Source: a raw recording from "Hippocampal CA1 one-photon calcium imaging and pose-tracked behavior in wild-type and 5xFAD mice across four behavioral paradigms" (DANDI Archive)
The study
The authors imaged dorsal hippocampal CA1 through a GRIN lens with a head-mounted miniscope in 47 freely moving mice, in three kinds of open field and a contextual fear task, to allow study of how cells represent place, movement, objects and context across days, genotypes and treatments.

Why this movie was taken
It is one of many recordings, not chosen for what it shows. Wild-type female H36, 8 months old, explores a 44 x 44 cm arena with four fixed objects, day 4 of 4; no drug is mentioned. GCaMP6s (AAV, CAG promoter) brightens as calcium rises in active neurons. Left: fluorescence, fixed contrast. Right: local rise above each pixel's 30th percentile, diffuse background removed, black 0 to white +62.6%; field-wide changes show only on the left. The clip covers 59.43 s from 495 s into the session; 178 frames, about 0.34 s apart, each averaging 10 raw frames, so fast events are blurred. Pixels 2.53 µm; rigid motion correction; lossy compression. Scored behaviour: object 3 in several bouts between 3.5 and 28.3 s, object 1 at 21.8-22.9 s, object 2 at 31.1-33.5 s; rearing bouts from 21.0 s on.

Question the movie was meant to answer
Which CA1 cells change their calcium signal, when and where in the field, and does this relate to the mouse's movement, position, rearing or object visits?

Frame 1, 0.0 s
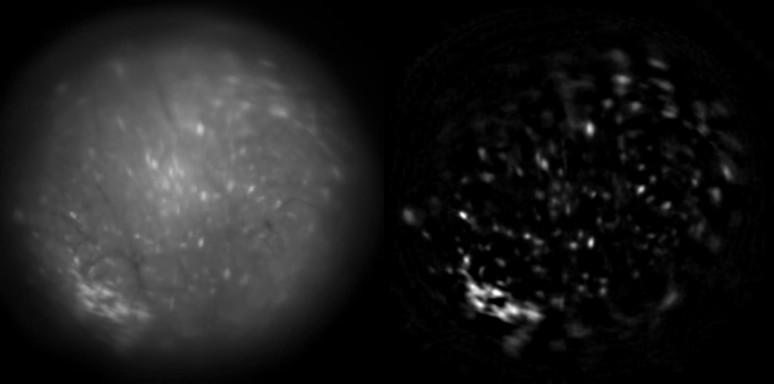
Pyramidal neurons packed in the CA1 cell layer of dorsal hippocampus, together with local interneurons, are being viewed from above through the lens. When a pyramidal cell fires, especially in bursts, calcium enters through voltage-gated channels and GCaMP6s brightens, then fades over a second or more, so each flash is a slow trace of recent spiking. In other work, many CA1 cells fire at particular places, so a mouse exploring four familiar objects should recruit changing, sparse sets of cells. The clip tests whether such changes follow movement, rearing or object visits, the first of which is scored at 3.5 s.

At the start, scattered compact spots the size of cell bodies stand above their own low levels, a few strongly and most weakly, which suggests a sparse active population with no obvious spatial grouping. Thin dark blood vessels cross the diffuse glow of out-of-focus tissue.

The exception is a continuous, branching mesh near the edge of the field, beside a vessel, already well above its low level. Its connected shape fits processes better than separate somata. Because CAG is not neuron-specific, astrocytes are possible, though overlapping dendrites or a tight cluster of active neurons could look similar. Its time course should help decide.

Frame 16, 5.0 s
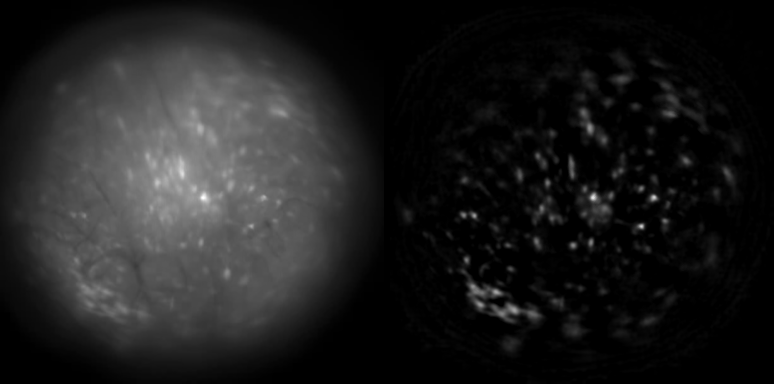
CA1 activity turns over cell by cell while the whole field stays sparsely active. A cell below the centre brightens by 0.7 s, then fades over about four seconds beside a neighbour that was already active and also dims. This fast rise and slow fall fits a brief burst of spikes followed by calcium clearance and slow GCaMP6s decay. By 5.0 s another central cell and a few to one side have brightened, so a partly different set is active.

The central cell lights up with a broader granular patch beside it, probably out-of-focus neurons or dendrites active at the same time. A similar haze appeared beside an upper cell at 0.7 s and faded slowly.

The branching mesh dims gradually and together, keeping its shape. That shared, slow decline suits astrocytic processes but does not exclude coactive neurons, and it began before the object 3 visit at 3.5 s. The newly active cells follow that visit, but one coincidence cannot separate object from place or movement.

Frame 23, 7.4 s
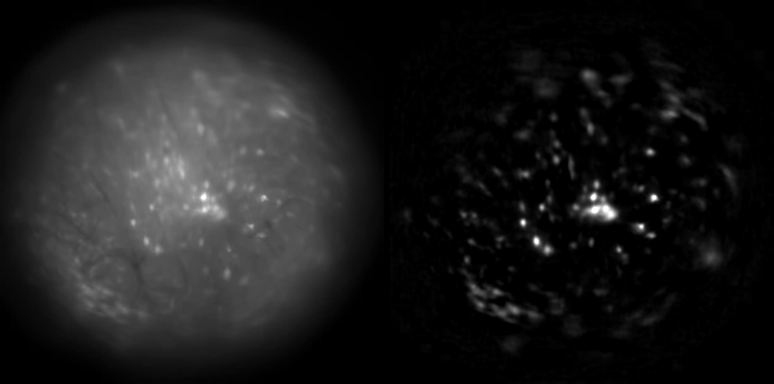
A local patch of CA1 has become the strongest signal in the field, rising more slowly than the spike-like flashes seen so far. The haze beside the central cell brightens first as a curved band, merges into a many-lobed structure several somata wide by about 6 s, then extends away from that cell until about 6.7 s and begins to fade. Since the neighbouring cell was already bright, the patch is not simply its blur, as my earlier reading might suggest. The gradual, spreading rise could be a calcium wave in an astrocyte and its processes, or neighbouring neurons and dendrites recruited in sequence; its decay may help separate these.

Elsewhere, discrete cells keep turning over. One above and to the side brightens by 6.0 s, and a small group on the opposite side of the patch by 6.7 s, while the earlier active pair farther out fades. These onsets are staggered, as expected if different cells code successive positions or actions, but no position is shown. The mesh keeps dimming, and the diffuse glow falls too, possibly from less neuropil activity.

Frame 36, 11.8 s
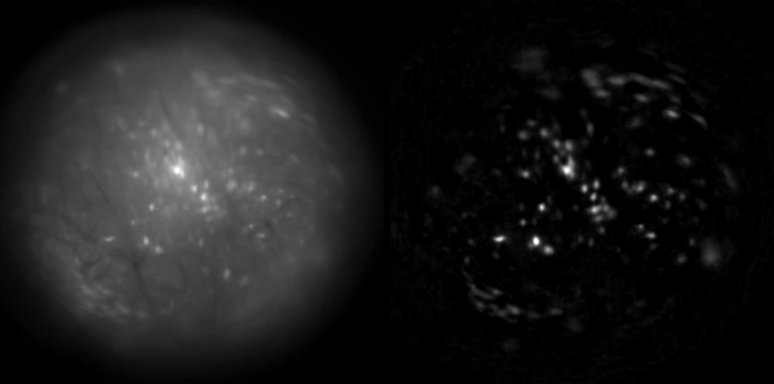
The strong central patch is now decaying, while activity shifts to cells on its far side. From 7.4 s it dims over about four seconds and separates into several soma-sized spots, most clearly by 11.8 s. That makes a cluster of coactive neurons with overlapping blur somewhat more likely than I suggested, though a slow astrocytic calcium event still fits.

A neighbouring cell brightens by 8.7 s. Farther out, a faint curved band precedes a compact bright cell at 9.4-10.4 s, and by 11.8 s signal has spread around that cell and to spots above it. Local signal has thus built up twice in adjacent tissue, perhaps through staggered recruitment of neurons. Propagation is not shown, and CA1 place fields are generally not mapped by neighbourhood in other work.

Toward the lens edge, elongated structures gradually join into an arc, probably processes. The mesh keeps fading, whereas a cell below the centre switches on abruptly by 11.8 s. Without position, none of this can be assigned to place or object 3.

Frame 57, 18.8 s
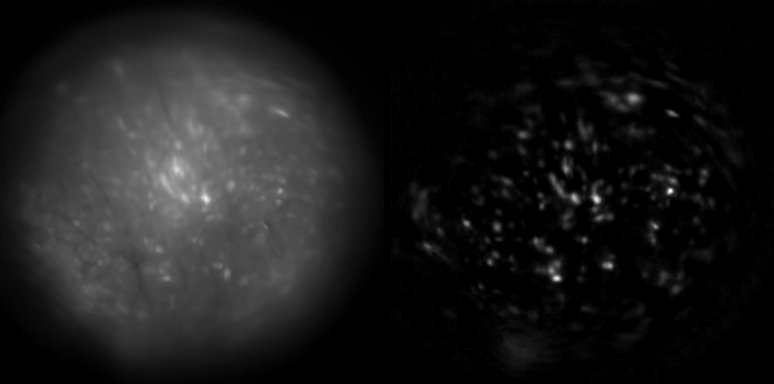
CA1 passes from a few strong transients to a broader, weaker population, then to a new set of bright cells. The cell that switched on below the centre stays bright until 12.8 s and fades by about 15 s, while its neighbour peaks near 14.1 s and then dims, as expected if neighbouring neurons burst at different times. From 14.1 s many dim cells appear between the centre and the mesh, and a group farther below builds to its brightest by 18.8 s. The mesh and the arc near the lens edge continue their slow decline, much slower than these single-cell handovers.

A separate, diffuse event begins at the lower lens rim at about 15 s and grows through 18.8 s, in raw fluorescence too. It has no visible somata, so probably neuropil or out-of-focus cells are gaining calcium together.

Between 17.5 and 18.8 s, a curved band and two adjacent spots brighten beside the fading central cell. The band recalls the start of the earlier patch, so probably dendrites or astrocytic processes are active again. This turnover precedes the scored rearing at 21.0 s, so rearing did not trigger it, though locomotion or changing position still could.

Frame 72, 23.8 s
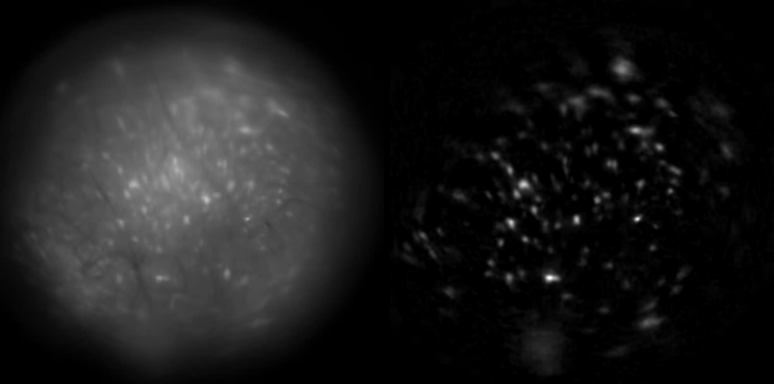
CA1 passes through a lull and then recruits a largely different set of cells. The curved band and its adjoining spots fade together by about 21.5 s, and a looped structure beside them follows by 23.8 s. Loss over a few seconds, shared with soma-sized spots, makes neuronal processes somewhat more likely here than a slow astrocytic event, without settling it.

From 22.2 s, a loose chain of cells beside the fading band brightens, peaking at 22.8-23.8 s. A cell just below the centre joins by 22.8 s, and by 23.8 s so does one in the lower group that was active at 18.8 s, or its close neighbour. Broader signals also rise toward the upper lens edge, probably from out-of-focus neurons or neuropil.

The diffuse event at the lower rim persists through the lull, still strengthening at 23.8 s while its centre creeps along the rim by about 40 µm at roughly 8 µm/s. It is therefore a slow process, separate from the single-cell turnover and begun well before the rearing.

The chain's recruitment falls within the scored rearing that starts at 21.0 s and overlaps the object 1 visit, so a new place, posture or object could drive it. A small tissue shift may contribute, since vessel contrast dips slightly, but the staggered onsets and selective fading suggest real activity changes.

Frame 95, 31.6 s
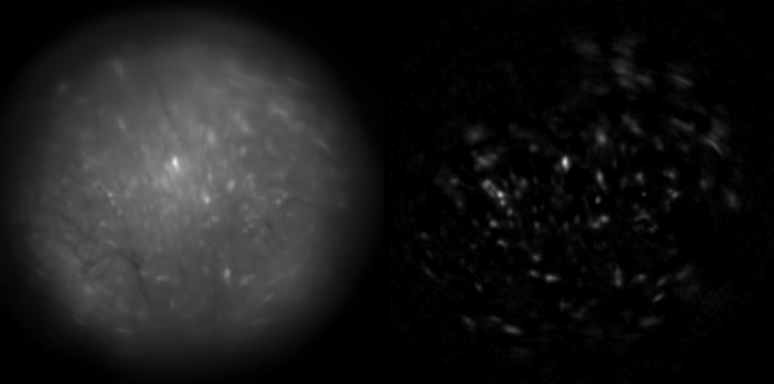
CA1 hands its strongest signal to one neuron while the earlier ensemble fades. This cell, just above the centre, begins brightening by 25.2 s, becomes brightest around 26.5-28.9 s and is still above its low level at 31.6 s. So long a plateau suggests repeated bursts rather than one burst plus slow GCaMP6s decay. A loop beside it appears by 25.9 s, peaks near 26.5 s and fades to half by about 27.5 s while the soma is still at its peak, so it is not just the soma's blur; probably nearby dendrites or neurons were briefly coactive.

In the lower group, a neighbour joins the already bright cell by 26.5 s, and both then decline. The diffuse event at the lower rim peaks near 24.2 s and is almost gone by 27.5 s. The loose chain also fades, many small cells below the centre glow weakly at 27.5-28.9 s, and an elongated cluster farther out strengthens from 30.2 s.

The bright cell turns on before the last, brief object 3 bout at 27.8-28.3 s and far outlasts it, so that contact did not start it; scored speed is highest, about 10 cm/s, at 26-28 s, so running or place is possible. The outer cluster starts before object 2 contact at 31.1 s, so approach, place or movement is possible there too. Sharper vessel outlines hint at a focal shift, which could exaggerate weaker changes.

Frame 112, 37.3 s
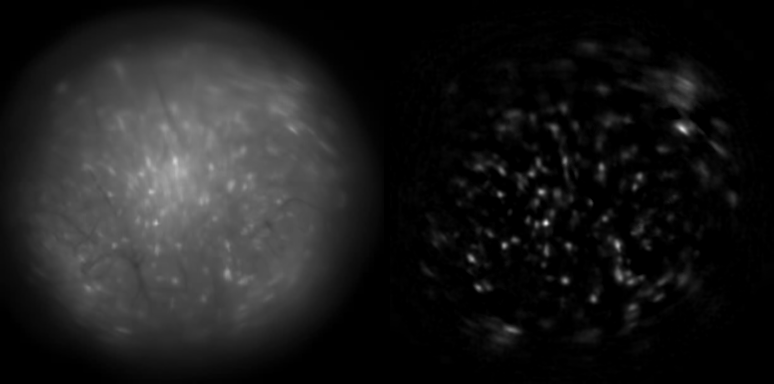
CA1 shifts from one dominant neuron to a broad population, with about twice as many cells active at once as at 31.6 s. The plateau cell dims through 33.6 s, and the elongated cluster weakens by 32.6 s. A cell below and to the side then peaks near 33.6 s, another below the centre near 35.3 s and a third between them at about 37 s. Each fades over a few seconds, as expected for staggered bursts. The central glow also strengthens, probably from out-of-focus neurons and neuropil joining in.

Spots form a diagonal chain into the centre at 33.6-35.3 s, then look more separate, which favours coactive neurons over one continuous process. A cell near the lens edge rises from 32.6 s and stays bright, suggesting repeated firing. From 36.9 s a haze beyond it brightens in raw fluorescence, so calcium is probably rising there in many processes at once. A fainter, diffuse glow also starts at the lower rim near the old mesh from about 36.3 s.

Recruitment starts during the object 2 visit but grows after it ends at 33.5 s, so leaving, movement or a new place may matter more than contact. The thin line at 37.3 s lies near a vessel, but residual tissue shift is below 1 µm, so real activity is likelier.

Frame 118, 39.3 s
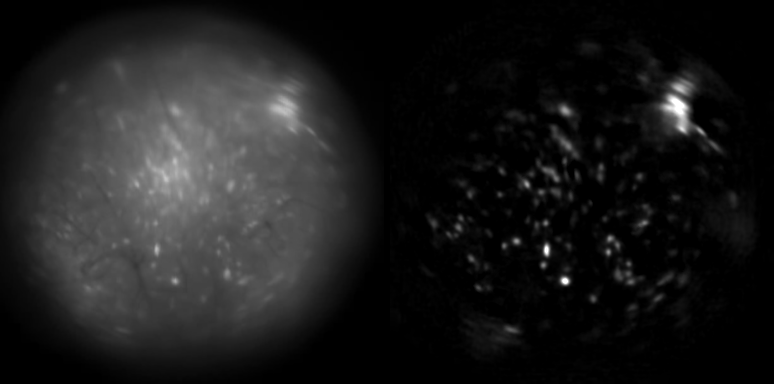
CA1's strongest calcium signal moves to a patch near the lens edge, beside the cell that was already firing there. Several parallel bands brighten from 37.6 s, then the signal intensifies toward that cell until the two merge by 39.3 s, with a haze on the inner side. The raw fluorescence rises too. The steady two-second build-up across connected structures, including a thin line trailing off along the vessel, could be an astrocyte with processes on the vessel. Neighbouring neurons and dendrites recruited together, stretched by edge optics, fit as well.

From about 38.6 s a second, diffuse glow appears at the adjacent rim, well separated from the patch, while the faint glow at the lower rim continues. Several slow local events are thus active at once.

Elsewhere, single cells behave like bursting neurons. One below the centre brightens quickly by 37.9 s and stays bright, a second above it joins by 38.9 s, and the bright cell above that fades. The central glow weakens, so the broad recruitment is probably ebbing. Neither an object visit nor rearing is scored now, and speed falls from about 6 to 2 cm/s beside the wall, so contact and rearing cannot explain the edge event, though slowing or place might.

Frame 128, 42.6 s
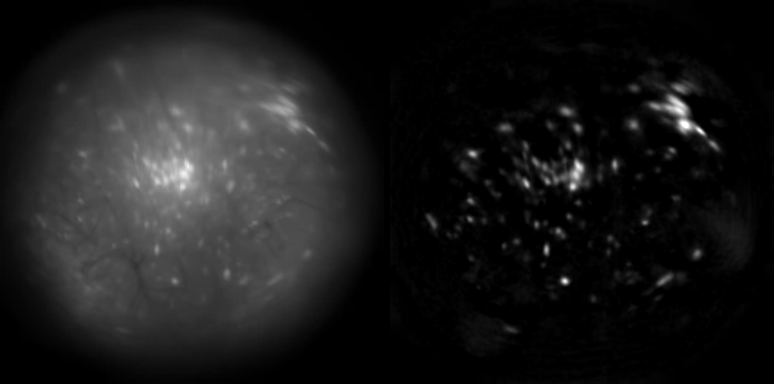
CA1's edge event passes its peak as a new central population is recruited. The edge patch is strongest around 40.0-40.3 s, then its inner haze and upper bands fade, while a compact spot where the thin line leaves along the vessel brightens by 41.0 s and holds. Different parts following different time courses suits several neurons and their processes firing in turn, although calcium spreading through an astrocyte toward the vessel still fits. The diffuse glow at the adjacent rim keeps going, with no somata in focus, so it is a separate slow event.

In the centre, scattered spots brighten from about 41.0 s, a curved band joins by 41.6 s, and both build into a dense cluster by 42.6 s, with raw fluorescence rising too. Its granular, soma-sized pieces suggest coactive neurons with dendrites or out-of-focus cells, much like the earlier central patch. A cell toward the outer lower side switches on by 41.0 s and stays bright, whereas the elongated cell below the centre and its round neighbour both fade gradually, as expected after single bursts.

Vessel sharpness stays steady, so the reshaping is probably activity. Neither an object visit nor rearing is scored here, and speed is only about 1 cm/s, so contact, rearing and running are unlikely to explain the central rise.

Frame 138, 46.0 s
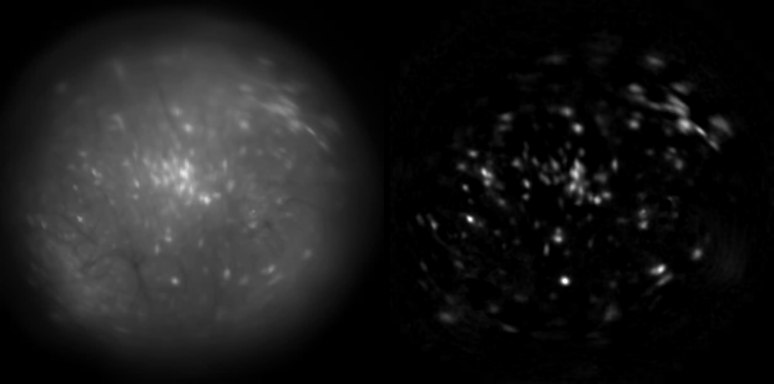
CA1's central ensemble peaks and then breaks up as neurons around it are recruited. The dense cluster is brightest at about 43.3-43.6 s, then dims through 46.0 s into separate soma-sized spots, while a short chain of cells on its lower side lights up by 45.0 s. Fading within a few seconds, with each spot on its own course, strengthens the case for coactive neurons over one astrocytic wave, though the chain's order does not show spread from cell to cell.

On the mesh's opposite flank from the edge patch, one cell brightens by 43.6 s and stays bright, and neighbours join from 44.3 s. A compact cell beside the elongated outer cluster rises from 45.0 s, and a small pair below the centre by 45.7 s. The round cell below the centre jumps back to full brightness at 44.0 s, showing a second burst.

The edge patch declines more slowly, leaving its compact spot and line. At the rim next to it, the diffuse glow has drifted about 60 µm farther from the patch since 42 s. The lower-rim glow also drifts, past the old mesh toward the outer edge. Such slow drift suggests neighbouring tissue being recruited in turn.

No object visit is scored. Rearing is scored at 44.5-45.0 s, after the cluster's peak, so it cannot have triggered it; place remains possible.

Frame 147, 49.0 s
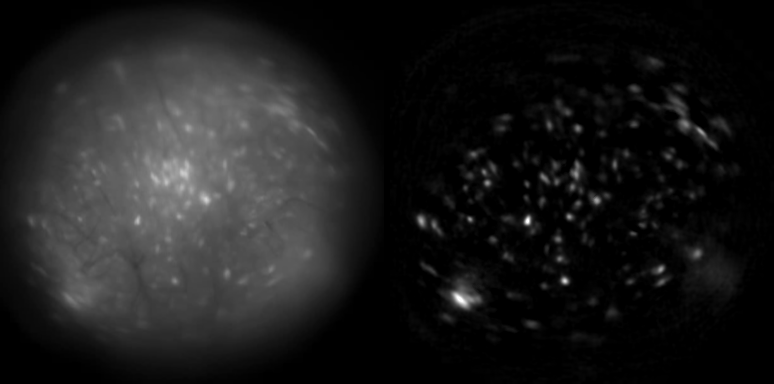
CA1's strongest signal moves to a new patch at the lens edge, across the field from the earlier edge event, while the central ensemble keeps breaking up. The new patch starts by 47.0 s as several faint spots, concentrates into an elongated body by 47.7-48.3 s and flares with a surrounding haze by 49.0 s. Raw fluorescence rises there too, so calcium has probably increased. Its first spots appear where the faint lower-rim glow had just drifted, so the patch may continue that slow event. A two-second build-up capped by a sharp jump suits nearby neurons joining in turn, one bursting strongly, though an astrocyte remains possible.

The diffuse glow at the opposite lower rim also strengthens and keeps drifting, still without visible somata.

Single cells show the fast version: one beside the fading cluster switches on between 48.3 and 49.0 s. A cell just below the cluster appears by 47.7 s and then dims, while one on its lower flank fades and re-brightens by 49.0 s, probably from a second burst. The persistent round cell finally declines.

Many weak cells are now scattered across the field, and vessel sharpness does not increase, so this is probably real activity. No object visit is scored. Rearing is scored at 47.9-49.6 s, so posture could contribute to the flare, but the first spots came before it.

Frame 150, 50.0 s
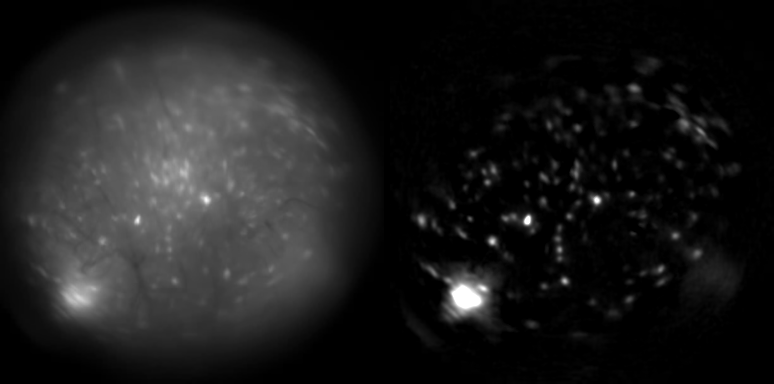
CA1's new edge event keeps accelerating. Within a second the patch grows from an elongated body into a mass about 75 µm across at half height, and its total fluorescence rise roughly triples. The jump at 49.0 s was therefore the start of a steeper climb, not its cap. Calcium is probably still entering or being released faster than it is cleared, through sustained bursting by several clustered neurons or store release in an astrocyte. A separate spot on its inner side and a thin streak leaving the patch brighten by 49.7-50.0 s, suggesting that neighbouring cells or processes are joining. The surrounding haze and stripes are probably mostly scattered light and edge optics, and display saturation hides the core.

Elsewhere, the re-brightened cell on the central cluster's flank peaks near 50.0 s, the compact cell that switched on beside the cluster reaches full brightness, and a smaller one between it and the patch switches on from 49.4 s. A beaded row below the centre becomes clearer, either aligned neurons or one process. The older edge event and the central ensemble fade. No object visit is scored, so contact cannot explain this surge. It continues after the scored rearing ends at 49.6 s, so holding that posture is not needed to sustain it.

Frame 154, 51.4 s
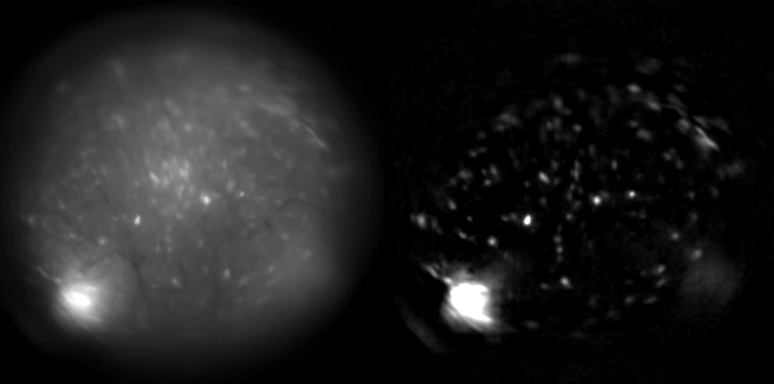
CA1's edge event is still climbing more than four seconds after its first spots appeared, so calcium supply still outpaces clearance. The patch widens at every step and absorbs the neighbouring inner spot by about 51.0 s. Raw fluorescence now rises to one rounded core about 95 µm across at half height, so the signal is truly stronger, though light scatter and display saturation exaggerate its spread. GCaMP6s would rise much faster after a single burst, so either several clustered neurons keep firing or an astrocyte is releasing stored calcium. The smooth merging does not decide between these, because blur could fuse separate somata. A calcium micro-wave, in which neighbouring CA1 cells are recruited slowly after viral GCaMP expression [PMC11265795], would also climb like this.

Single neurons behave independently. The compact cell between the patch and centre is still bright but fading steadily from its peak at 50.0 s, as is the cell on the central cluster's flank, while a smaller one on its outer side brightens by 50.7 s. The beaded row below the centre fades together, consistent with one process or coactive cells.

At the older edge event, a streak sharpens at 51.4 s, though vessel sharpness does not increase, so local activity is likely. No object visit is scored, and the brief rearing at 50.7-51.3 s came after the climb began.

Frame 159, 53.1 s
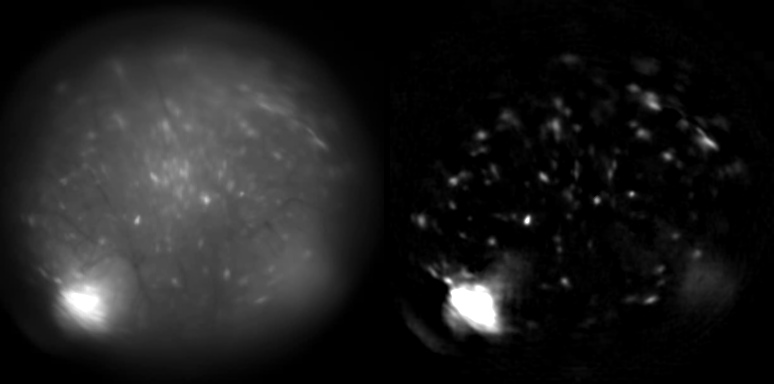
CA1's edge event is still growing, but more slowly: the saturated outline changes little after 52.0-52.4 s, while the raw core keeps broadening, from about 95 µm at 51.4 s to 112 µm at 53.1 s at half height. More than six seconds after onset without visible decay, this needs continuing calcium supply. Prolonged firing by several clustered neurons, a slowly advancing micro-wave or astrocytic store release all fit. The core's elongation could reflect separate somata blurred together, and the haze spreading inward is probably mostly scattered light.

Single neurons continue their own turnover. The compact cell between patch and centre keeps fading slowly, without a second rise, and the cell on the central cluster's flank and the beaded row dim too. A forked pair of thin, probably dendritic, structures beside the centre appears by about 52.0 s. An elongated outer lower cell and another near the older edge event brighten by 52.7-53.1 s. No object visit or rearing is scored and the mouse is almost still, so contact, rearing and running cannot explain these onsets.

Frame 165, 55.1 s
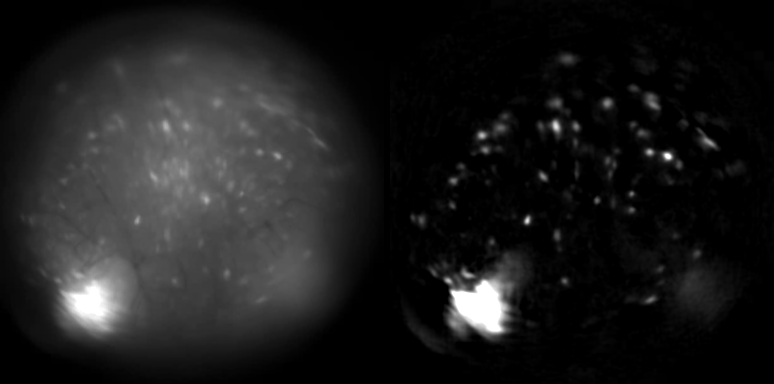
CA1's edge event reaches its greatest extent, while a new set of neurons switches on across the upper half of the field. The patch's raw core broadens toward the centre to about 126 µm at half height by 54.1-54.7 s, then stops growing, and its inner border breaks into lobes by 54.1-54.4 s. Separate lobes fit clustered somata or processes more than a single smooth astrocytic rise, although eight seconds without clear decay still allows slow store release.

Among single neurons, one on the older edge event's side begins rising by 53.4 s, is bright by 54.1-54.4 s and stays so, with a neighbour joining it. A cell above the centre brightens by 53.7 s, and another farther out by 54.7-55.1 s. These staggered onsets, visible in raw fluorescence, suggest real bursts. Several weaker spots appear together at 54.1 s, as the patch's border changes, so a small focal shift may contribute there. The compact cell between patch and centre keeps dimming. No object contact or rearing is scored, and the mouse is almost still.

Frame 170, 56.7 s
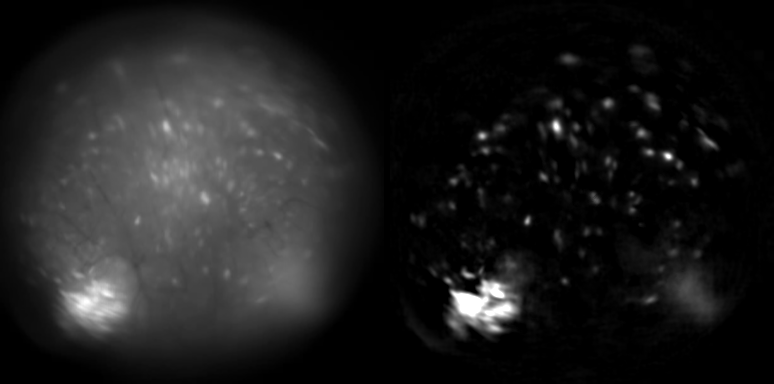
CA1's edge event finally turns over: calcium falls in the outer core while inner parts stay high or still gain. The rounded raw core dims from about 55.4 s and breaks into streaks by 56.4-56.7 s, while the saturated patch splits into finger-like lobes that reach slightly farther toward the centre. Total fluorescence falls by about a quarter in under two seconds, which suggests that calcium supply stopped in the core and clearance took over. Since 50.0 s the patch's centre has shifted inward by about 50 µm, roughly 7 µm/s. Separate parts with different timing and slow travel favour neighbouring neurons and dendrites recruited in turn, at a speed within the range of hippocampal calcium micro-waves reported elsewhere, 5-25 µm/s [PMC11265795]. Astrocytic branches could still look like this, and edge optics may stretch the streaks.

Across the field, the diffuse glow that began at the rim near 38.6 s strengthens further, in raw fluorescence too. It has drifted about 200 µm along the lens edge at roughly 10-12 µm/s, so it is a slow travelling event of out-of-focus cells or neuropil rather than new recruitment in place. A cell above the centre brightens further, and weak spots appear in the central and lower field from 55.7 s. No object contact is scored, and the turnover begins before the scored rearing at 56.1 s.

